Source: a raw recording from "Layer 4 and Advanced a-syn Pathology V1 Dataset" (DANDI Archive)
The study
Alpha-synuclein preformed fibrils, which seed Lewy-like aggregates, were injected into mouse primary visual cortex (V1), and neuronal calcium was imaged there in vivo: layer 4 at 3-6 months after injection, and another mouse line at a later stage.

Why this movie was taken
It is one of many runs, collected to follow V1 activity; nobody chose it for what it shows. It is a spontaneous activity run in live Scnn1a-Cre:GCaMP8s mouse 1273, 3 months after injection; the file does not say whether this mouse got fibrils or was a control. Two-photon imaging of GCaMP8s, a calcium indicator mainly in layer 4 excitatory neurons, brighter when they fire; it does not label aggregates. Left: fluorescence, fixed contrast. Right: same field, dF/F against each pixel's 30th percentile in this clip, black 0% to white +69%; fine speckle is noise, embossed edges are tissue motion. The clip covers 59.6 s in 150 frames, each averaging 4 raw frames taken at 10 Hz (0.4 s per frame), from raw frames 1494-2093 of 3000. Frames were rigidly aligned (largest shift 4 px) and smoothed; bleaching was not corrected. Scale not recorded; the picture may be rotated or mirrored.

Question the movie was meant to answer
Which cells, if any, change in calcium signal during this spontaneous run, when, and are changes isolated or shared across the field?

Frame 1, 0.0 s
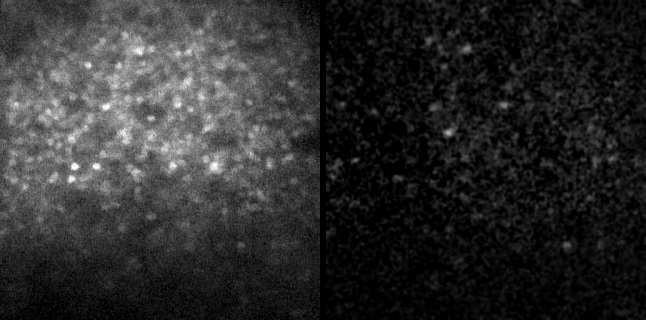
Layer 4 excitatory neurons of mouse V1 are mostly quiet at the start of this clip, with only a scattered few carrying raised calcium. These cells are the main cortical target of visual thalamic input and pass it on to layer 2/3, and they also excite one another under local inhibition. When one fires, calcium enters through voltage-gated channels and binds GCaMP8s, so brightness follows spiking with a lag and a decay that outlasts the spikes. The densely packed bright dots are probably somata over a haze of labelled neuropil. Their steady brightness mixes indicator expression, resting calcium and focus, so the brightest cells need not be the most active; the sparsely labelled, darker zone may reflect fewer expressing cells, depth or overlying vessels.

Against each pixel's own baseline, a handful of separate soma-sized spots stand out, the strongest near the middle of the labelled band and one lone cell in the dim zone. Neighbours stay near baseline, which fits sparse firing rather than a shared population event, though these signals could be decaying from spikes before the clip. The run asks whether spontaneous activity stays this isolated. Fibril-seeded synuclein could alter excitability, but aggregates are unseen and this mouse's treatment is unknown.

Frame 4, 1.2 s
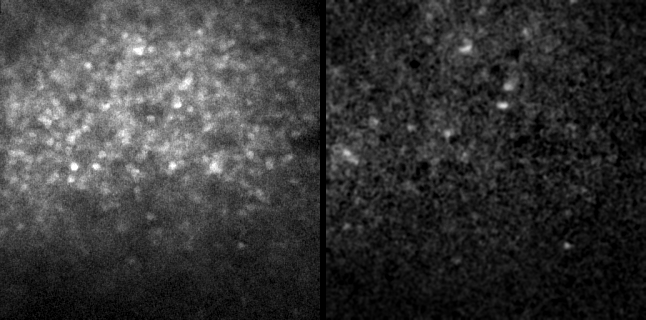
A few more layer 4 neurons raise their calcium over this second, each on its own schedule, while the one that was strongest at the start, mid-band, stays active. It looks fainter at 0.4-0.8 s mainly because the tissue around it lifts, and it is back to its starting level by 1.2 s, so it may have fired again. By 0.8 s a closely spaced pair at one edge of the labelled band has brightened, and a cell farther along the band has joined its already raised neighbour, which also strengthens. A cell near the band's outer margin climbs more gradually. These signals persist to 1.2 s, as expected if brief spiking loads GCaMP8s with calcium that then clears more slowly. Adjacent cells rising together may share input or excite each other, but two examples cannot separate that from chance.

Beneath them, the tissue between somata lifts slightly by 0.4 s and stays up. This may be weak shared neuropil activity from many dendrites and axons, though a small focus shift could also contribute. Strong somatic responses remain confined to a few cells, so there is no population-wide burst.

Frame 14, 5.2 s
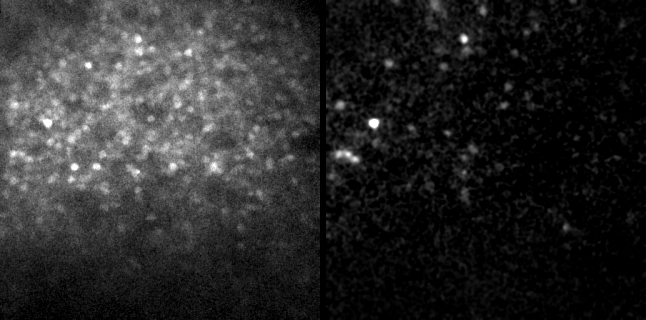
A small, scattered group of layer 4 neurons becomes active almost together and stays active, while most of the population remains near baseline. Between 2.0 and 2.4 s, a cell toward one side of the band, the nearby edge cluster and a cell near the outer margin all brighten sharply. Their GCaMP8s signals remain strong to 5.2 s, probably through repeated spiking, since a brief burst would be expected to fade sooner. Their near-synchrony suggests shared input or recurrent excitation, but one episode cannot exclude coincidence.

Other cells keep separate schedules. Two mid-band neurons rise by 2.0 s, and one quickly fades while the other lasts past 3.2 s. The neighbouring pair seen earlier dips, strengthens around 4.0 s, then weakens again. The edge pair now looks like at least three adjacent somata.

By 5.2 s the diffuse signal falls, most on the side away from the edge cluster. Neuropil activity may be subsiding, but the darkening extends into the sparsely labelled zone, so a focus or illumination change could contribute.

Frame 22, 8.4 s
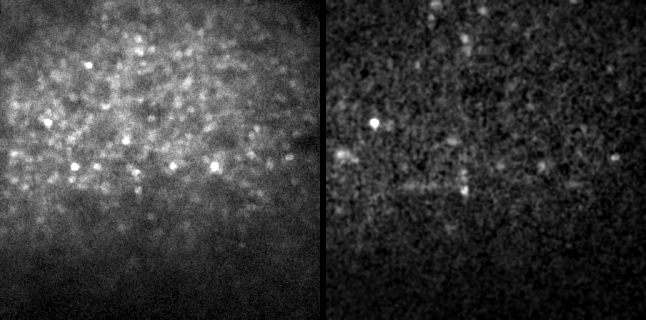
The neurons that became active together around 2 s now go separate ways, so their shared onset did not lead to a lasting shared state. One soma keeps a strong GCaMP8s signal through 8.4 s, probably by continued spiking. The cell near the outer margin and the edge cluster lose much of theirs between 5.6 and 6.4 s, then stay weakly raised, as expected if firing slows and calcium is pumped out.

Other layer 4 cells take over at low density. A neighbour of the persistent cell brightens at 8.0 s and is already fading at 8.4 s, while a cell on the far side of the band strengthens over those two frames. A spot at the band's inner border also brightens, but a streak beside it at 8.4 s suggests motion, making that rise less certain.

The diffuse drop at 5.2 s reversed by 5.6 s and has fluctuated since, even in the sparse zone, which weakens the earlier idea of subsiding neuropil activity and favours focus or brightness changes.

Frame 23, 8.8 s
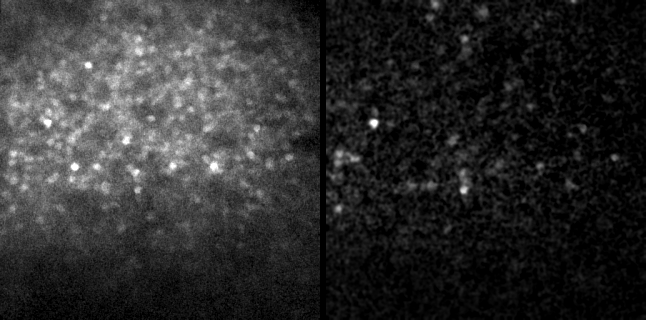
Activity keeps turning over among single layer 4 neurons without recruiting the population. The long-active soma stays strongly raised, so it has probably kept spiking since about 2 s, while its neighbour continues to fade. The far-side cell that had just strengthened dims but remains visible, and more than half of its loss matches the fall of the haze around it, so its own calcium has declined only modestly. Meanwhile, a separate cell near the edge cluster, toward the sparse zone, brightens, and the cluster itself stays moderately raised as distinct neighbouring somata.

The inner-border spot persists at 8.8 s, and the streak beside it has given way to two weak soma-sized spots. This makes real calcium signals there more plausible than the last note allowed, though motion is not excluded.

The haze between somata dims across most of the band and slightly in the sparse zone, again suggesting a focus or brightness change, perhaps with less neuropil activity.

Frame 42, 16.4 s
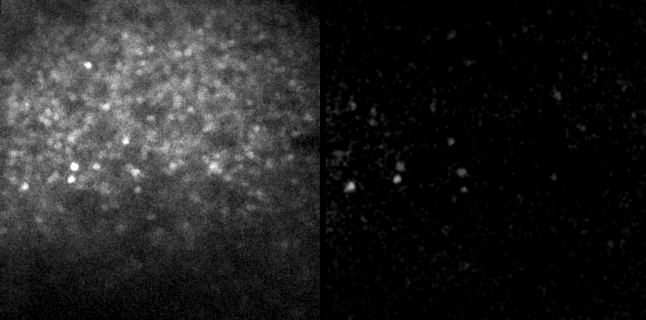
The long-active layer 4 neuron winds down, though not smoothly, and other single cells near the band's inner border take over. Its GCaMP8s signal weakens from 10.0 s, recovers partly at 11.6-12.0 s, and nears baseline by 16.4 s. A decline this slow and uneven probably reflects thinning spikes with a late extra burst, since calcium clearance alone should be quicker and steadier.

Several cells rise together around that partial recovery. Its neighbour and part of the edge cluster brighten modestly between 11.2 and 12.0 s, while an inner-border cell, which had faded by 11.2 s, and a mid-band cell climb to strong peaks at 12.4-12.8 s. Shared input is possible, but most of the rises are small. That second rise of the inner-border cell, confined to a soma, favours real renewed firing over the motion suspected earlier. The mid-band cell drops by 14.0 s, while the inner-border one stays strong past 15.2 s, so whatever they shared was brief.

Two further cells follow in turn: one toward the edge cluster is strong by 14.0 s, and another beside a steadily bright soma peaks near 15.2 s. Both remain raised at 16.4 s. This staggered order may reflect recurrent spread or independent input. The haze rises and falls field-wide, without matching population firing.

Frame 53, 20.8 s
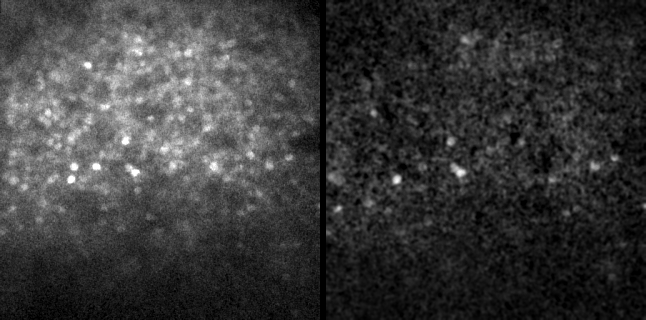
A mid-band layer 4 neuron and two touching somata at the inner border become active almost together. The mid-band cell is the one that fired around 12.4 s, but the touching pair are different somata from its inner-border partner then, which stays weak now. The pair starts climbing by 17.2 s and the mid-band cell joins by 18.0 s; both peak around 18.0-18.4 s, after which the mid-band cell fades faster while the pair stays raised. The same neuron has thus risen with different neighbours, which suggests shifting shared input or coincidence rather than one fixed group firing again.

Other cells keep their own timing. The cell toward the edge cluster fades to near baseline by 19.2 s, just as the one beside the steadily bright soma fires again and holds to 20.8 s. Weaker, short-lived signals appear in a few border cells on both sides.

The haze climbs from below baseline, most clearly across the band at 20.8 s. Several somata look brighter there with little dF/F gain, so returning focus probably explains much of it, though some neuropil activity is possible.

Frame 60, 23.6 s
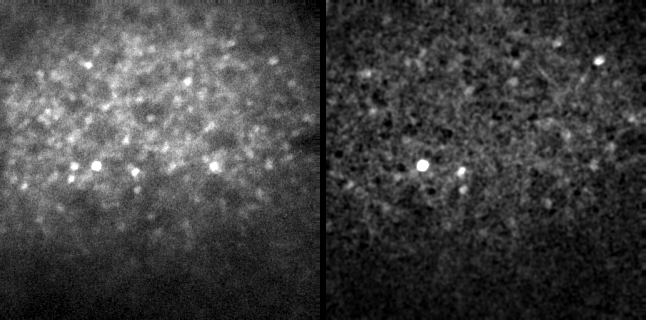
One layer 4 neuron at the inner border, close to the cell beside the steadily bright soma, starts a strong, sustained response. Its GCaMP8s signal, weak just before, steps up at 21.2 s, reaches the display ceiling by 21.6 s and stays there to 23.6 s, so it probably keeps spiking. Its neighbour fades from 22.8 s, after only about a second of joint activity.

The touching border pair now separates: one soma strengthens by 22.4 s while its partner weakens. A third cell just toward the sparse zone, the inner-border one that was strong near 12.8 s, rises with the first. The mid-band cell meanwhile decays to near baseline, so coupling among these neighbours, if real, is loose. Two nearby cells toward the outer margin rise in sequence, near 21.6 and 22.4 s, and then weaken.

The tissue itself moves: from about 22 s to 23.6 s it slides by a fraction of a soma's width, resting somata sink below baseline and thin, process-like streaks appear as the haze reaches its highest level so far. Such displacement commonly accompanies running in awake mice [PMC7318612], but behaviour is not recorded here. At 23.6 s a lone cell at the band's far side brightens within one frame, and the same displacement may contribute to it, to the smaller rises and to the haze.

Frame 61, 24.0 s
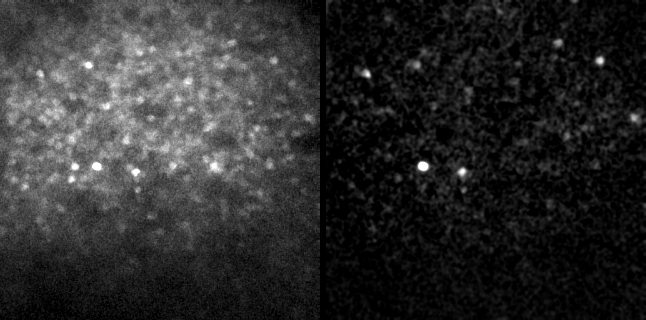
The same few layer 4 neurons stay active while the diffuse signal around them collapses, so somatic firing and haze are largely separate here. The strongly active inner-border cell still sits at the display ceiling at 24.0 s, probably through continued spiking, and the soma from the former touching pair stays high with slight weakening. Its companion toward the sparse zone fades most, as expected if its firing has stopped.

The lone far-side cell remains bright as the somata sharpen again and the process-like streaks disappear, making a real calcium response more likely than the last note allowed. A cell on the opposite side of the band and another at the far edge also strengthen, though refocusing could contribute.

The haze falls across the whole band and into the sparse zone within 0.4 s. With somata sharpening at the same time, this favours recovery from a focus shift over a sudden loss of neuropil activity.

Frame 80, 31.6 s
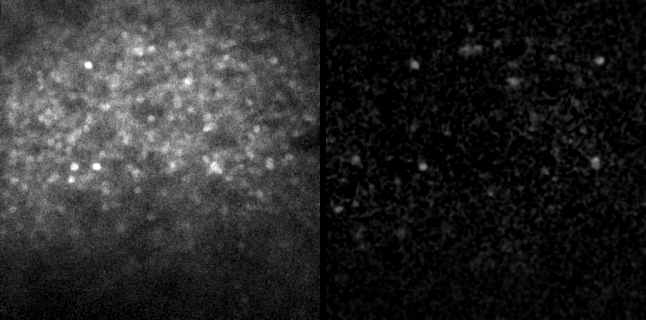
Layer 4 firing thins out: the inner-border neuron that dominated the field winds down, and only weaker, scattered cells replace it. Its GCaMP8s signal stays very strong through 28.0 s, falls sharply by 29.2 s and keeps fading to 31.6 s. After some 7 s of probably repeated spiking, the firing most likely slowed quickly, with sparser spikes and calcium clearance leaving the tail. The surviving soma of the touching pair had already faded by 25.2 s and is near baseline by 28.0 s, while its neighbour stayed active, so the two were not driven together.

The far-side cell weakens by 29.2 s and recovers at 30.4 s, against a haze that is raised at both times. This favours renewed firing over focus change. A mid-band cell brightens at 29.2 s, drops, then weakly returns at 31.6 s; adjacent outer-margin somata rise at 30.4 s and stay modestly raised.

The haze dips at 25.2 s and fluctuates afterwards without any population burst, so small dim signals remain uncertain.

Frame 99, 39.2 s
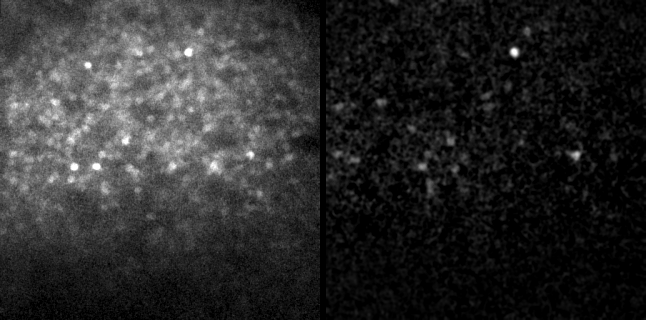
One layer 4 neuron near the outer margin now dominates, firing in two bouts while other cells respond briefly around it. Its GCaMP8s signal appears by 32.8 s, is very strong at 34.0 and 35.2 s, and sinks to a weak level by 38.0 s. It is strong again at 38.8 and 39.2 s, which a single decaying transient cannot explain, so renewed spiking is likely. The inner-border neuron that dominated before keeps a weak signal throughout, probably from occasional spikes.

A mid-band cell toward the opposite side is strong at 34.0 s but weak by 35.2 s, as expected from a short burst. The two far-side cells active earlier fade, and a neighbour at that edge brightens from 36.0 s and peaks at 36.4 s. By 38.0 s another far-side cell and a distant mid-band one are raised; both remain so at 39.2 s, the mid-band one more weakly. Shared input is possible, but one such pairing proves little.

The haze is raised on one side at 32.8 s and on the other at 35.2 s without matching somatic recruitment, so uneven focus change or motion probably contributes alongside any local neuropil activity.

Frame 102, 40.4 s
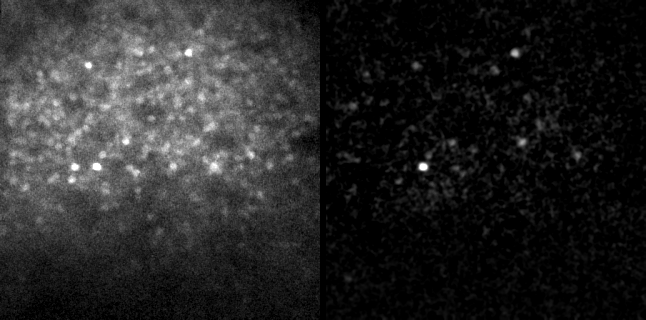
The inner-border layer 4 neuron that dominated from about 21 to 29 s fires strongly again as the outer-margin cell's second bout winds down. Its GCaMP8s signal had never quite returned to baseline; it is weak at 39.2 s, strong at 39.6 s and at or near the display ceiling by 40.0 s, where it holds. GCaMP8 sensors are known to rise within milliseconds of a spike [PMC10060165], so this stepwise climb over several frames probably reflects a train of spikes adding calcium. The outer-margin cell fades through 40.0 and 40.4 s, as expected if firing slows, and the far-side cell dims too.

At 40.0 s a faint, thin link runs from the active soma toward a weakly raised neighbour. It may be a calcium-filled dendrite, but it breaks into dim spots by 40.4 s, so noise or motion remains possible. That neighbour gains nothing, giving no sign of recruitment. Another inner-band cell rises modestly at 40.0-40.4 s.

The haze lifts at 39.6 s, then falls field-wide by 40.4 s while this soma stays bright, so its response is local.

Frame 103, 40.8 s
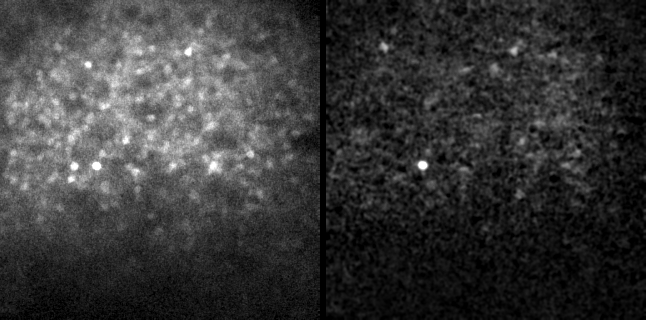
The inner-border layer 4 neuron keeps its calcium high alone, with no sign that it draws neighbours in. Its GCaMP8s signal stays at the display ceiling at 40.8 s, so it is probably still spiking, although saturation would hide any change in rate. The weakly raised neighbour toward which the thin link pointed does not strengthen, and no link is visible now, so the dendrite reading gains no support.

The outer-margin cell stands out less from its surroundings than at 40.4 s, as expected while calcium is cleared after its second bout. A mid-band cell and a far-side one also lose contrast, mostly because the haze rises around them. One soma near the outer margin, on the edge-cluster side, newly brightens, but a single frame cannot establish firing.

The haze rebounds across the band within 0.4 s while somata blur and shift slightly, and short streaks and dark spots appear between them. Tissue motion or a focus shift therefore explains this better than a population burst, and some of the weaker somatic changes, including that new spot, may share that cause.

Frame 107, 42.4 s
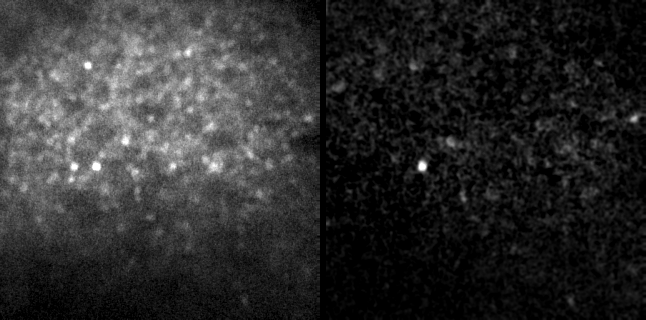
The inner-border layer 4 neuron sustains its calcium alone for more than 2 s, with no clear slowing yet. Its GCaMP8s signal stays at or near the display ceiling to 42.4 s. Its saturated spot is smaller at the end, but the haze beneath it has fallen too, and the soma's rise above its surroundings does not decline. Continued spiking is therefore likely, though saturation hides its rate.

The two raised cells near the outer margin lose their signals. The newer one, on the edge-cluster side, rises, peaks at 41.2 s and fades in step with the haze, so tissue displacement may account for it. Replacements stay few: a cell at one edge is raised at 41.6-42.0 s and fades, while one at the opposite edge strengthens from 41.6 to 42.4 s as the haze falls, which favours real firing. The mid-band soma near the dominant cell reappears only at 42.4 s, too late and too briefly to show recruitment.

The haze peaks field-wide at 41.2 s, including the sparse zone, while the tissue slides by a fraction of a soma's width; it then falls steadily as the dominant soma stays bright, again favouring motion and focus change over population firing.

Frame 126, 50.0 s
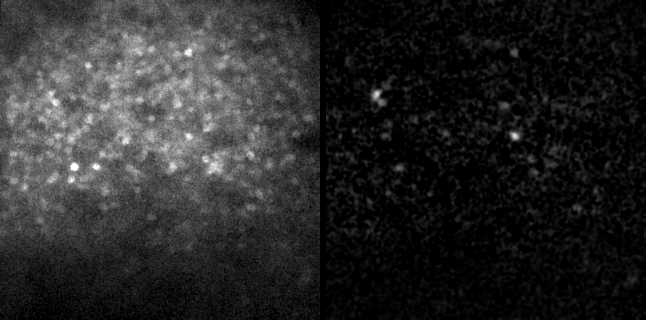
The inner-border layer 4 neuron stops dominating, and activity passes to several scattered cells without a population burst. Its GCaMP8s signal is still strong at 43.6 s, falls by about half by 44.8 s and is gone by 47.6 s, as expected if spiking thins and calcium is cleared. As it falls, the steadily bright soma beside it jumps at 44.8 s and peaks at 45.2 s, then declines unevenly to 50.0 s, probably with some continued firing. The falling cell gains slightly at 45.2-45.6 s, too little to show that either drives the other.

Several other cells rise in the same second or so. The cell toward the edge cluster that fired near 14 s climbs from 43.6 s and peaks at 45.6 s, another neuron peaks at 44.8 s, a spot near the outer margin appears at 45.2 s, and the outer-margin cell of the two earlier bouts starts a third at 45.6 s and holds past 46.8 s. Such a cluster may reflect shared input, but the onsets are staggered and few. The neuron that peaked at 44.8 s weakens, then is strong again at 47.6 s with a touching neighbour. This looks like renewed firing, and the pair persists to 50.0 s, by when a separate mid-band cell has also appeared.

The haze nearly vanishes field-wide at 48.8 s and returns by 50.0 s. A brightness or focus change probably explains this, so the smaller somatic dips then may not reflect reduced firing.

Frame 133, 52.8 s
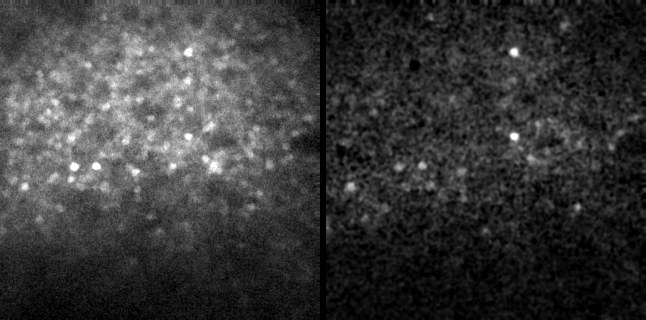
The mid-band layer 4 neuron that had just appeared becomes the most persistent active cell, while the touching pair drops out and the outer-margin cell of the earlier bouts fires again late. The mid-band soma stays raised throughout and brightens further at 52.4 and 52.8 s, which probably reflects renewed spiking. A second soma nearby peaks modestly at 51.2 s and fades by 52.8 s, so the two are not locked together. On the sparse side, a cell rises at 50.4-50.8 s and then declines slowly, a separate brief response.

The outer-margin cell stays weakly raised until it jumps at 52.8 s, its fourth rise in 20 s, so this neuron is prone to repeated bouts. That jump exceeds the haze rise, but one frame is not decisive: the haze climbs field-wide from 52.4 s, the tissue slides by a fraction of a soma's width, and a previously visible soma drops below its baseline at 52.8 s, as expected if it leaves focus. The same shift could have hastened the pair's loss and produced the weak rises along the inner border, including one in the neuron that dominated twice before, so a population burst is not supported.

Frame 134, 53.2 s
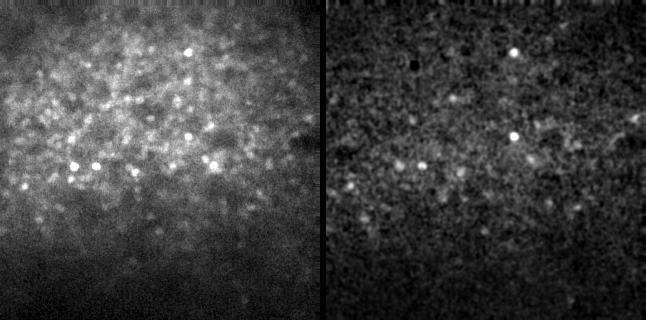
Two layer 4 neurons, the mid-band cell and the one near the outer margin, hold their raised calcium while a row of inner-border cells gains modestly. The outer-margin jump persists at 53.2 s, so it now looks more like real firing than a one-frame focus effect. The mid-band soma also stays very bright, and both are probably still spiking, although slow GCaMP8s decay alone could carry a signal across 0.4 s.

Along the inner border, the neuron that dominated twice before strengthens clearly and its neighbours only slightly. They could share weak input, but several of these somata are bright at rest, the surrounding signal shifts in patches, and the soma that fell below baseline remains dark while the tissue is most displaced. A continuing focus or position shift could therefore produce part of their rise. An edge cell fades slightly as a spot beside a streak brightens at the opposite edge, where motion is likely. Strong activity still belongs to a few separate cells, not the population.

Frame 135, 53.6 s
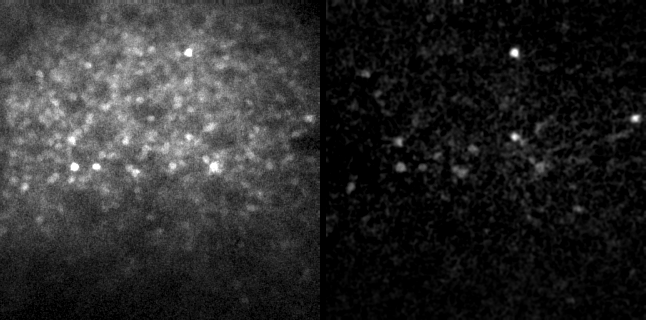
Two layer 4 neurons keep raised calcium as the haze collapses, while most of the modest inner-border gains shrink. The outer-margin cell stays at or near the display ceiling at 53.6 s, so its response is clearly separate from the haze and probably reflects continued spiking. The mid-band soma remains strong but smaller and dimmer, as expected if its firing slows, although the field-wide darkening could contribute.

The inner-border soma that had strengthened most falls to a weak signal, while its neighbour and a soma farther along decline less. This uneven loss with the haze supports focus or brightness change as part of their earlier rise. A nearby soma just inside the band newly appears, but one frame is not decisive.

The spot at the band's edge becomes a compact, strong, soma-sized signal against the falling haze, so real firing is more likely than the last note allowed. The same edge cell brightened near 24.0 s and from 41.6 s, each time as the haze fell after the tissue had been displaced. It may respond to whatever moves the brain, perhaps body movement or arousal, but three episodes could still be coincidence, and faint streaks beside it keep a motion contribution possible.

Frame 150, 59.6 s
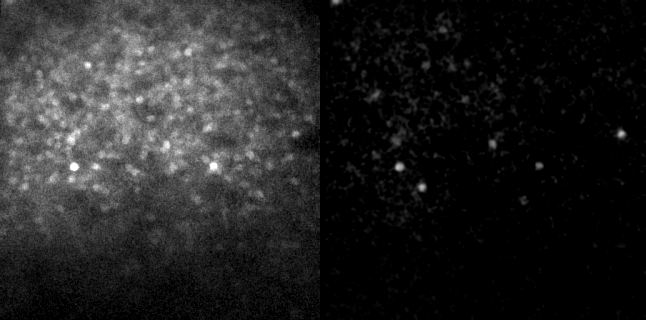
Layer 4 activity passes to other single neurons once more, and the clip ends without a population burst. The mid-band cell is weak by 54.4 s and nearly gone by 55.6 s, supporting the suspicion that its spiking was slowing. The outer-margin cell stays very bright through 54.4 s, then declines to baseline by 59.6 s. A separate outer-margin soma peaks at 54.4 s and fades gradually, as expected after a brief burst.

The edge cell's smooth decline through 55.6 s supports real firing over motion. Its neighbour takes over, strong at 56.8 s and brightest at 57.6-58.4 s. A steadily bright inner-border soma climbs to 57.6 s, probably through repeated spiking, and remains raised at 59.6 s. As it fades, a nearby cell toward the sparse zone strengthens, and another appears mid-band.

The haze rises at 57.6 s and falls by 58.4 s, while these main responses persist. Across this minute, strong activity is sparse and mostly asynchronous, with occasional small groups sharing an onset.

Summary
Layer 4 excitatory neurons of V1 relay thalamic input and excite one another under inhibition. GCaMP8s reports their spiking indirectly, as calcium that rises quickly and clears more slowly. Through the minute most somata stayed near baseline while activity passed among a few cells: about 45 of some 260 resolved spots rose more than 25% above their surroundings for at least 0.8 s, typically 3 at a time and never more than 10. A small scattered group brightened almost together at 2.0-2.4 s, then diverged. A mid-band cell rose with one inner-border cell near 12.4 s and with a different touching pair near 18.0 s. Some neurons came back repeatedly. One inner-border neuron dominated from 21.2 to about 29 s and again from 39.6 to about 43.6 s, and one outer-margin neuron fired in four bouts, starting near 32.8, 38.8, 45.6 and 52.8 s. A touching pair was active from 47.6 to about 52 s and a mid-band cell from 49.6 to 54 s, followed by new single cells to 59.6 s. Long responses probably reflect repeated spiking. In three episodes (about 22-23.6, 40.8-42.4 and 52.4-53.6 s) the tissue slid by a fraction of a soma's width, somata changed focus and the haze rose by roughly 15%, so motion explains much of the largest haze changes.

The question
The movie answers this partly. Scattered single neurons clearly change, mostly on separate schedules: different cells are raised at 0.0, 16.4, 31.6, 50.0 and 59.6 s, among many quiet ones. Small groups sometimes rise close together (2.0-2.4, 11.6-12.4, 18.0, 44.8-45.6 s), but the largest coincidence, five onsets within 0.8 s, is no more than expected when each cell's onsets are shifted randomly in time. No population burst appears. The shared haze changes are not reliable neural events: at 23.6-24.0 s and 53.2-53.6 s haze collapsed while strong somata stayed bright, although some neuropil activity during movement is not excluded. Weak responses, exact spike timing and correlation strength remain unresolved, and the movie cannot link any of this to synuclein, because treatment is unknown and aggregates are unlabelled.

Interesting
1. Some neurons hold high calcium for several seconds and then do so again (one inner-border cell at 21.2-28.0 and 39.6-43.6 s, one outer-margin cell four times). This could mean sustained firing, strong recurrent drive or slow calcium clearance, in a few unusually active cells. I am fairly sure of the durations and of the repeats, unsure of the cause. Targeted electrical recording with faster imaging would separate spikes from clearance, and comparing fibril and control mice would test relevance.

2. One cell at the band's edge brightened during or just after each of the three tissue displacements (near 24.0, 41.6 and 53.6 s) and then decayed over seconds. Displacement often accompanies running [PMC7318612], and a minority of V1 excitatory neurons respond to running even in darkness, with similar results in layer 4 [PMC5030095], so this may be a movement- or arousal-related neuron. My confidence is low: there are three episodes, the cell was picked out from many, and a focus shift could contribute. Recording running and pupil size with a structural marker for depth would test it.

3. A steadily bright inner-border soma still shows further rises (44.8-50.0 s, around 57.6 s). It may combine high expression or resting calcium with ordinary firing. The rises are fairly convincing, the cause of its brightness is not: in a visual stimulation run of what looks like the same field, no comparably bright soma sits there, so slightly different depth or changeable resting calcium is possible. A calcium-insensitive reference marker and repeated imaging of that cell through depth would help.

